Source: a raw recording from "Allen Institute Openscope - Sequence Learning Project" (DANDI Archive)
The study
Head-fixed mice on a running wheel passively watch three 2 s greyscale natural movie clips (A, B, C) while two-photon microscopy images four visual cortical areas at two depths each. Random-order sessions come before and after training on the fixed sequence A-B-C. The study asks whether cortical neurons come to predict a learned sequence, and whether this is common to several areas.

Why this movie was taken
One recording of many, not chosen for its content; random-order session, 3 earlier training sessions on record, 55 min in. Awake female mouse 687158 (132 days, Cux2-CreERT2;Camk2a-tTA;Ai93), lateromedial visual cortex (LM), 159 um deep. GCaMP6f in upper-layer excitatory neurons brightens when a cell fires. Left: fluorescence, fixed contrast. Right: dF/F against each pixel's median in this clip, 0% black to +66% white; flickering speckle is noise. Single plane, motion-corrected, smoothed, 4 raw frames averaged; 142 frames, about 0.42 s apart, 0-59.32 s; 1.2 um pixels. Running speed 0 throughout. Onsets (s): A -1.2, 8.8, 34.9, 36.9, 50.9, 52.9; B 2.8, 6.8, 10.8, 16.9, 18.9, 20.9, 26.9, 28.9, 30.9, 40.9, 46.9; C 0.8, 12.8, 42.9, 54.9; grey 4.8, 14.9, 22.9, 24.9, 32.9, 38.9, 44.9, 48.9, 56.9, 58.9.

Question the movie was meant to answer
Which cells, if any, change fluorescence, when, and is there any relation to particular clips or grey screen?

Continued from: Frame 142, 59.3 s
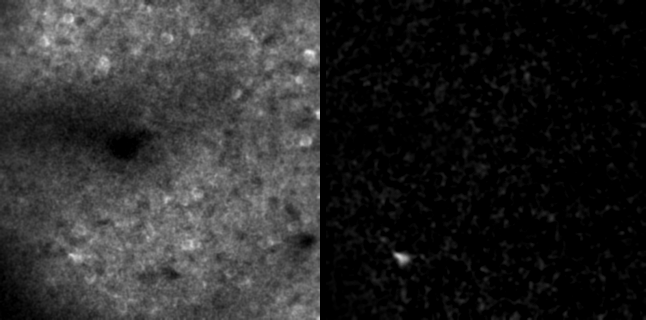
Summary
This patch of LM layer 2/3 fires sparsely: small groups of excitatory neurons burst briefly, and GCaMP6f fluorescence then falls as calcium clears, usually to 20-40% of its peak within 0.4 s. The strongest group is a trio: one soma below the vessel shadow, one near the paired dark spots and one beside the lower dark patch, often with a weaker fourth cell. They fired late in clip B at about 8.8, 12.6, 18.9, 20.6, 22.7, 28.6-29.0, 30.7, 32.8, 42.9 and 48.8 s, sometimes lighting dendrites. A shadow-margin soma fired in mid-B, in the six B clips from 16.9 to 30.9 s. Clip A drove an ordered response in all five full presentations: a soma by the shadow's tapering end and, often more weakly, one near the lower dark patch within 0.5 s, then one lower-tissue neuron at 0.8-1.0 s and its neighbour, peaking or still high at 1.3-1.4 s. A border soma fired as three of four C clips ended (2.9, 15.1, 56.8 s). Grey was mostly quiet, apart from carry-over and isolated flares.

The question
This movie answers it well for a few cells. Individual neurons change, and their timing follows clip content. The trio was seen in ten of eleven B clips, missing only the one at 2.8 s, and never in A, C or grey apart from bursts straddling B's end. The A pair fired in five of five full A clips (9.7-10.1, 35.8-36.2, 37.9-38.3, 51.7-52.2, 53.9-54.3 s) and in no other clip. Late C is moderately supported, mid-B holds only for part of the minute, and no cell was reliably tied to grey. In the same field of this mouse the next day, the matched trio fired in the last four of seven B clips and the matched early-A soma in four of five A clips, supporting stable tuning. The trio fired before A, B, C and grey, so current content explains it better than prediction.

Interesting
1. The trio's order and relative strength vary: the cell beside the lower dark patch led at 18.5 and 32.4 s, but its partners dominated at 32.8 s. They may share input yet differ in image tuning or excitability. The variation is fairly clear, its cause is not. Faster imaging over many repeats, with spike inference and frame-shuffled clips, could separate these.

2. Diffuse neuropil fluorescence rises by about 5-10% within 2 s of several grey-to-clip changes (16.9, 34.9, 40.9, 46.9 and 50.9 s), but barely at 26.9 s, although running speed is zero. Recovery from adaptation during grey, or arousal, could do this. The tissue's resting pattern gives little evidence of a plane shift at these times; a clearer disturbance comes at 15.6 s. I am fairly sure of the rise, unsure of the cause. Face and pupil video and a calcium-insensitive marker would test it.

3. An elongated structure in the lower tissue flares at 15.6 and 59.3 s and more weakly at 24.0 s, all in grey. It could be spontaneous dendritic calcium or an obliquely cut soma. It is also weakly raised in B at 18.1-18.5 and 32.0 s, so it is not grey-specific, and movement may contribute at 15.6 s. Volumetric imaging could trace it to its soma, and longer grey periods could test spontaneity.

